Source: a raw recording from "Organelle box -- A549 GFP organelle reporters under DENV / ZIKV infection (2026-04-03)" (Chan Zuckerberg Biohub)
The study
Live A549 human lung adenocarcinoma cells, each well carrying one GFP-tagged organelle marker, were imaged in 3D every 6 h on a spinning-disk confocal, uninfected or after adding Dengue or Zika virus.

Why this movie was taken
It is one of 9 fields filmed with this marker in the Dengue well (C6), part of a systematic collection that also has Zika (D6) and uninfected (A6, B6) wells; it was not picked for any event. Left panel: GFP-tagged MAP1LC3B, a marker for autophagosomes, as a maximum projection that may not span the whole cell depth, shown with gamma 0.7; the brightest parts can saturate. Right panel: label-free phase of the same field, one plane. 0.352 µm per pixel. There are only 4 frames, at 0, 6, 12 and 18 h after the first; filming began a few hours after virus was added, dose not given. No channel reports which cells are infected. Cells can move, divide or detach unseen between frames. Contrast is fixed, with no correction for bleaching, drift or focus. Fields of one well may overlap and are not independent replicates.

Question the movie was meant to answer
Do the distribution and brightness of the MAP1LC3B signal, and the shape and number of cells, change over 18 h in a Dengue-virus well, and does this differ from the uninfected wells?

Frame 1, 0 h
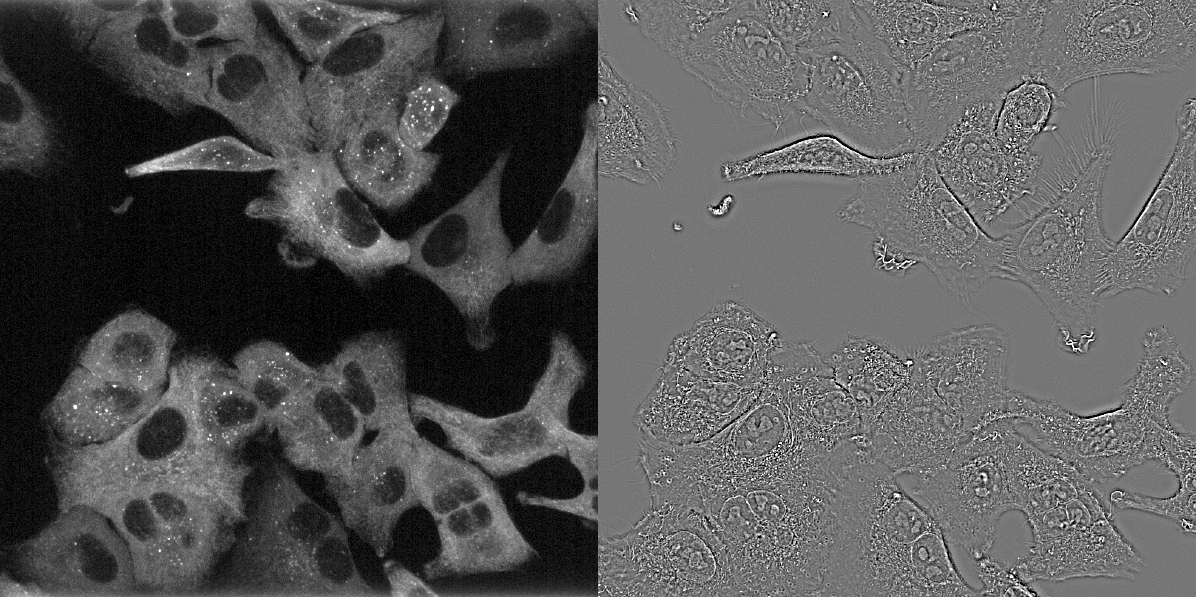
These A549 lung epithelial cells carry GFP-tagged MAP1LC3B (LC3B), which reports on autophagy. Soluble LC3B is spread through the cytosol. When autophagy starts, it is joined to phosphatidylethanolamine on forming autophagosomes and gathers into puncta, which are lost after fusion with lysosomes, where acid quenches GFP and proteases degrade the cargo. Puncta number therefore reflects formation minus clearance, and more puncta could mean either induction or a block. In other work, Dengue virus replicates on remodelled ER and engages autophagy, including breakdown of lipid droplets; this series asks whether LC3B and cell health shift as infection proceeds.

A few hours after virus addition, most LC3B is still diffuse and largely excluded from nuclei, with scattered small puncta, consistent with basal autophagy. The cells differ: a compact cell at the edge of the upper group holds many large, bright puncta, and its neighbour has a moderate number, while the angular cell beside them has very few. Stress or cell-to-cell variation could explain this, and infection cannot be assigned. Most cells are flat and well attached in two groups around a gap, some appear binucleate, and phase shows fine retraction fibres, suggesting recent edge withdrawal. There is no widespread rounding or lysis.

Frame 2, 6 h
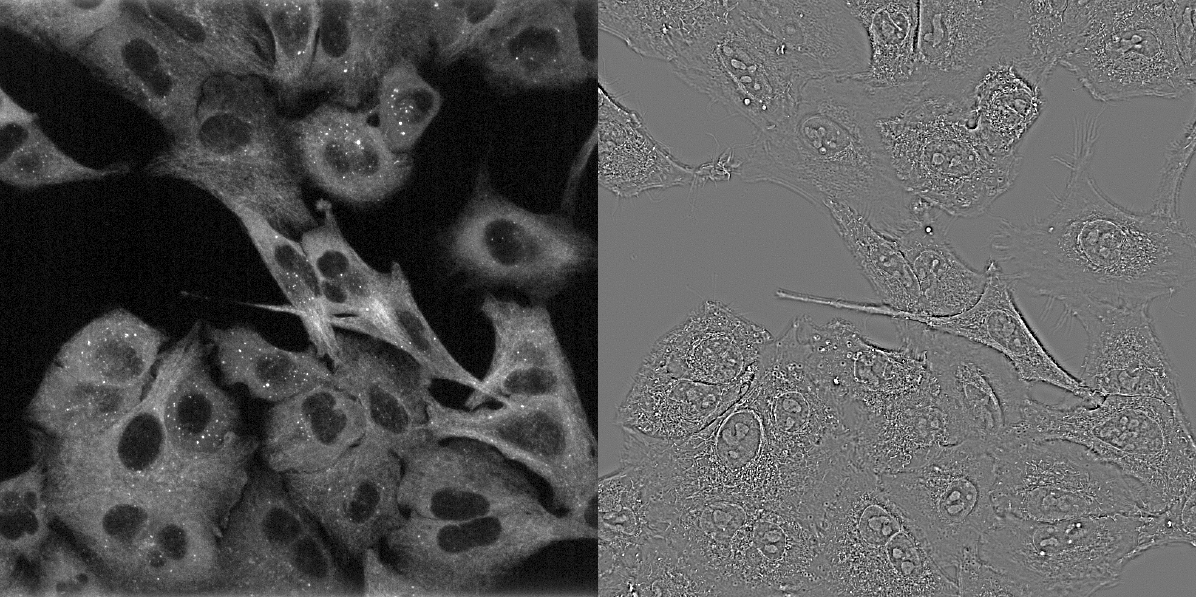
The cells mostly moved and changed shape over these 6 h, without a field-wide shift in autophagy. Elongated cells now span part of the gap and touch both groups, one with a long, thin process that is probably a retraction tail. Such migration is ordinary for subconfluent A549 cells, and 6 h sampling leaves the origin of these cells uncertain.

LC3B remains mainly cytosolic, with scattered puncta. What is probably the same compact, puncta-rich cell now holds fewer, gathered to one side of its nucleus. Its spots have therefore not simply accumulated, which argues against a sustained block in clearance there, though turnover between frames was unseen. Its neighbour keeps a perinuclear cluster, while the likely former angular cell has spread and still has few. The bridging cells show brighter, fibrous LC3B, perhaps reflecting microtubule association, though thickness and overlap also brighten a projection. Nuclei and cell edges look intact, so there is no clear cytopathic effect yet.

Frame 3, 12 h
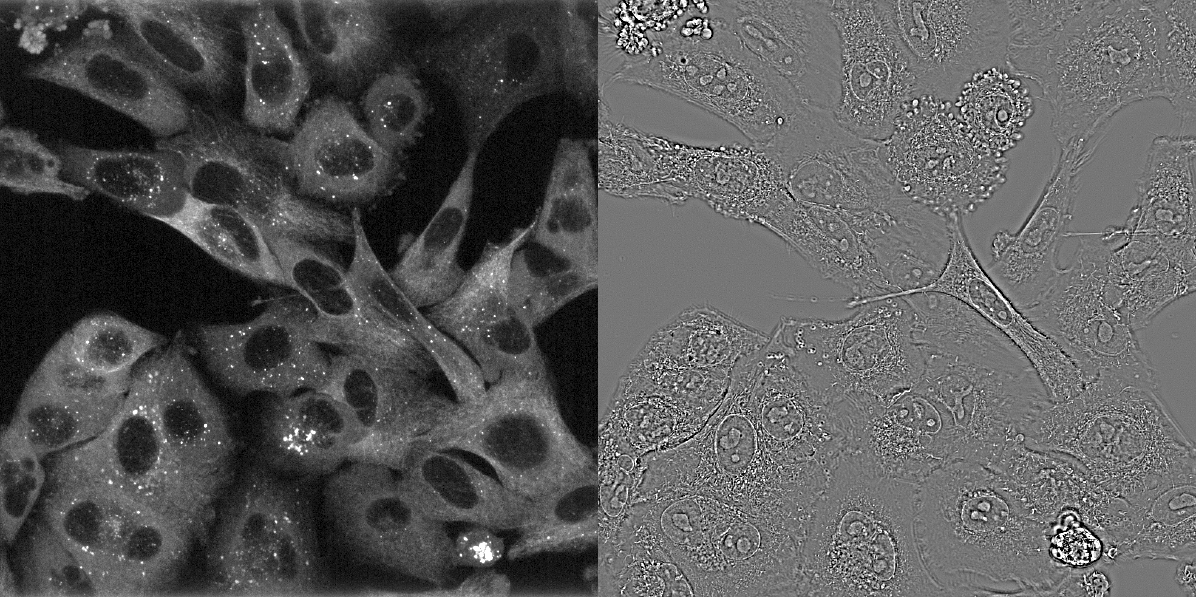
Autophagosomes are now more prominent in many cells, unlike at 6 h. Puncta that stand out from the surrounding cytosol rise from about 10 to 15 per 1,000 µm² of cell, and the bright ones nearly double, even leaving out the most extreme cell and the debris. They still hold only a few per cent of the LC3B signal, so most of the soluble pool has not moved onto membranes. The strongest change is in a cell of the lower group, probably the one with the indented nucleus: its few small puncta have become a dense juxtanuclear cluster of large, bright ones, going from about 1% to at least 13% of its signal, while its diffuse LC3B has dimmed. That fits lipidation drawing down the soluble pool, with vesicles gathering near the microtubule-organizing centre, but thinning or leakage could also dim the cytosol. Induction and blocked clearance remain indistinguishable.

Some cells are also under strain. The compact cell and its neighbour now have blebbed margins with nuclei still visible. Blebbing means cortical contraction and need not mean death: a cell in an uninfected well also blebs and smooths again. A shrunken, refractile body packed with LC3B lies where the lower of two paired cells was at 6 h, and that cell is no longer recognizable, so it probably died there. A granular clump at the field's edge is of unseen origin. Most cells stay spread, and nothing here ties these events to Dengue.

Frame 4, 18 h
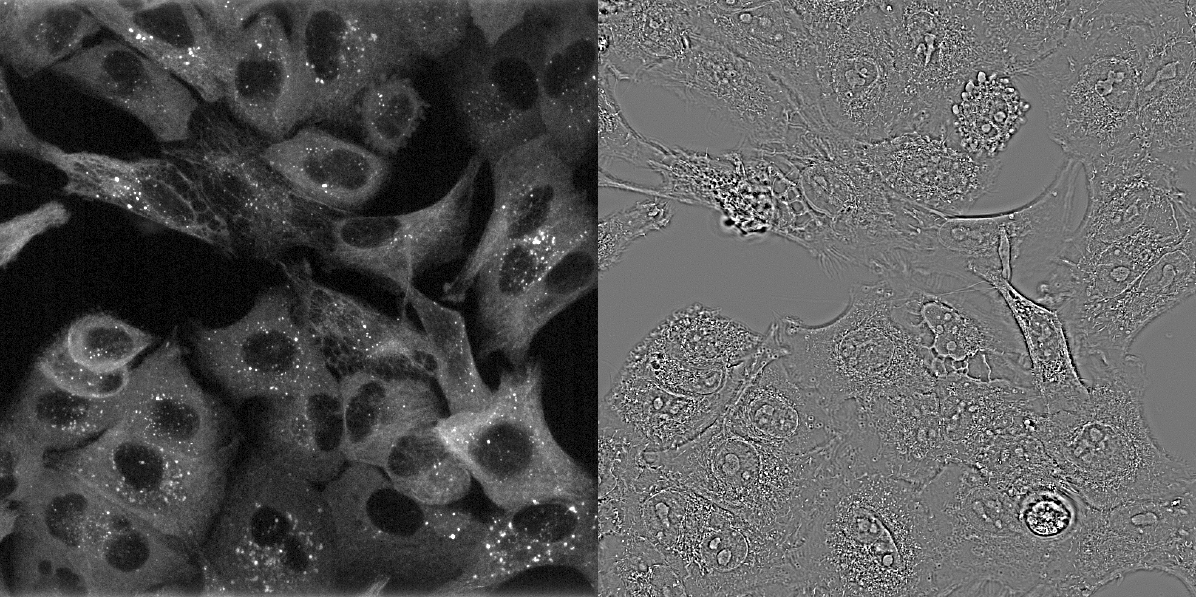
LC3B puncta keep changing cell by cell while the diffuse pool thins, and vacuolation now joins them. The cell with the dense juxtanuclear cluster at 12 h probably lies in the same place but now has only sparse puncta, so its structures were likely cleared or dispersed, arguing against a lasting block there. Meanwhile other cells have gained large, bright puncta, including one between two nuclei in the right-hand group and two in the lower group. Diffuse LC3B within cells is about 30% dimmer than at 0 h, having fallen at each time point as cells spread, so the same protein is probably shared over a larger, thinner area.

In at least two cells, one in the gap and one in the upper group, LC3B is squeezed into a mesh around rounded spaces, a few micrometres across, that exclude it, with matching vacuole-like outlines in phase. These are probably swollen ER, endosomes or macropinosomes. Zika virus can cause ER-linked vacuolation in other work (PMC7508361), but stress can too.

The compact cell still blebs, but its neighbour is now smooth-edged and attached, so it has probably survived its blebbing. A round refractile body with little LC3B signal lies about 10 to 15 µm from the LC3B-packed one of 12 h and is probably the same remnant, its GFP since lost. A new refractile clump with little LC3B of its own sits over the vacuolated upper cell. Most cells remain attached.

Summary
LC3B moves between a soluble cytosolic pool and a lipidated form on autophagosomes, seen as puncta whose number balances formation against lysosomal clearance. At 0 h LC3B was mostly diffuse with scattered puncta, except in a compact cell already rich in them. By 6 h cells had moved into the gap, LC3B was still mainly cytosolic, and what was probably that cell held fewer puncta. By 12 h many cells had more prominent puncta, and one had a dense juxtanuclear cluster. The compact cell and its neighbour blebbed, and one of a pair of cells had probably died, leaving an LC3B-packed body. By 18 h the cluster had apparently gone, other cells had gained large puncta, and at least two cells had vacuoles that squeezed LC3B into a mesh. The neighbour had probably stopped blebbing. Most cells stayed attached, while diffuse LC3B dimmed steadily as they spread. Prominent puncta therefore rose unevenly, and some cells probably cleared theirs. Induction and impaired clearance cannot be separated in the rest.

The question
The movie, read beside other fields, answers it partly. Prominent puncta per cell area rise about 1.9-fold from 0 to 18 h here and 1.7 to 1.9-fold in two other Dengue fields, against 1.0 to 1.4-fold in three uninfected fields. This overlaps when only bright puncta are counted, and dimmer cytosol makes puncta stand out more; one uninfected field also gains dense perinuclear clusters. Work on Dengue-infected A549 cells reports more LC3 puncta at 36 h (PMC8540618). Diffuse brightness differs more clearly: median in-cell signal falls about 30% here and about 20 to 25% in the other Dengue fields, but changes by about 5% or less in the uninfected ones, so bleaching alone is unlikely. Cells cover 57% then 71% of this field, and nuclei counted by eye rise only from about 30 to 35. Uninfected fields go from 50 to 54% up to 86 to 87% cover, with about 30 nuclei becoming roughly 50 or more. I saw no dividing cell here, though another Dengue field has some. Slower population growth and thinner, dimmer cells fit Dengue stress, but one Dengue well cannot separate this from well differences, and no signal identifies infected cells.

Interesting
1. Vacuolated cells at 18 h. The spaces exclude LC3B and match phase outlines in both cells; in the upper group a refractile clump lies beside them. Another Dengue field shows clustered phase vacuoles at 12 h, without the LC3B mesh, and I saw no clear equivalent of the mesh in three uninfected fields. They could be swollen ER, endosomes or macropinosomes. I am confident of the vacuoles, not of their origin or link to virus. ER and endosome markers, dextran uptake and viral antigen staining would test this.

2. Ring-like LC3B around rounded cells in the left part of the lower group, one at 12 h and two nested at 18 h. These may be cells enclosed by neighbours; in other work, LC3 is lipidated onto vacuoles formed by entosis (PMC5813257). However, the two cells already overlapped at 6 h, the rims are broad and smooth, and one ringed cell keeps a tapered tip, so overlap or a thick edge is more likely. The original z-stacks, a membrane dye and ROCK inhibition would help.

3. Apparently reversible blebbing. The compact cell's neighbour blebbed at 12 h but was probably smooth at 18 h, suggesting cortical contraction it survived. An uninfected cell also blebbed, smoothed and blebbed again, so this is not specific to Dengue. Confidence is moderate, because identity across 6 h is inferred. Imaging every few minutes with a caspase reporter and a membrane-integrity dye would test it.

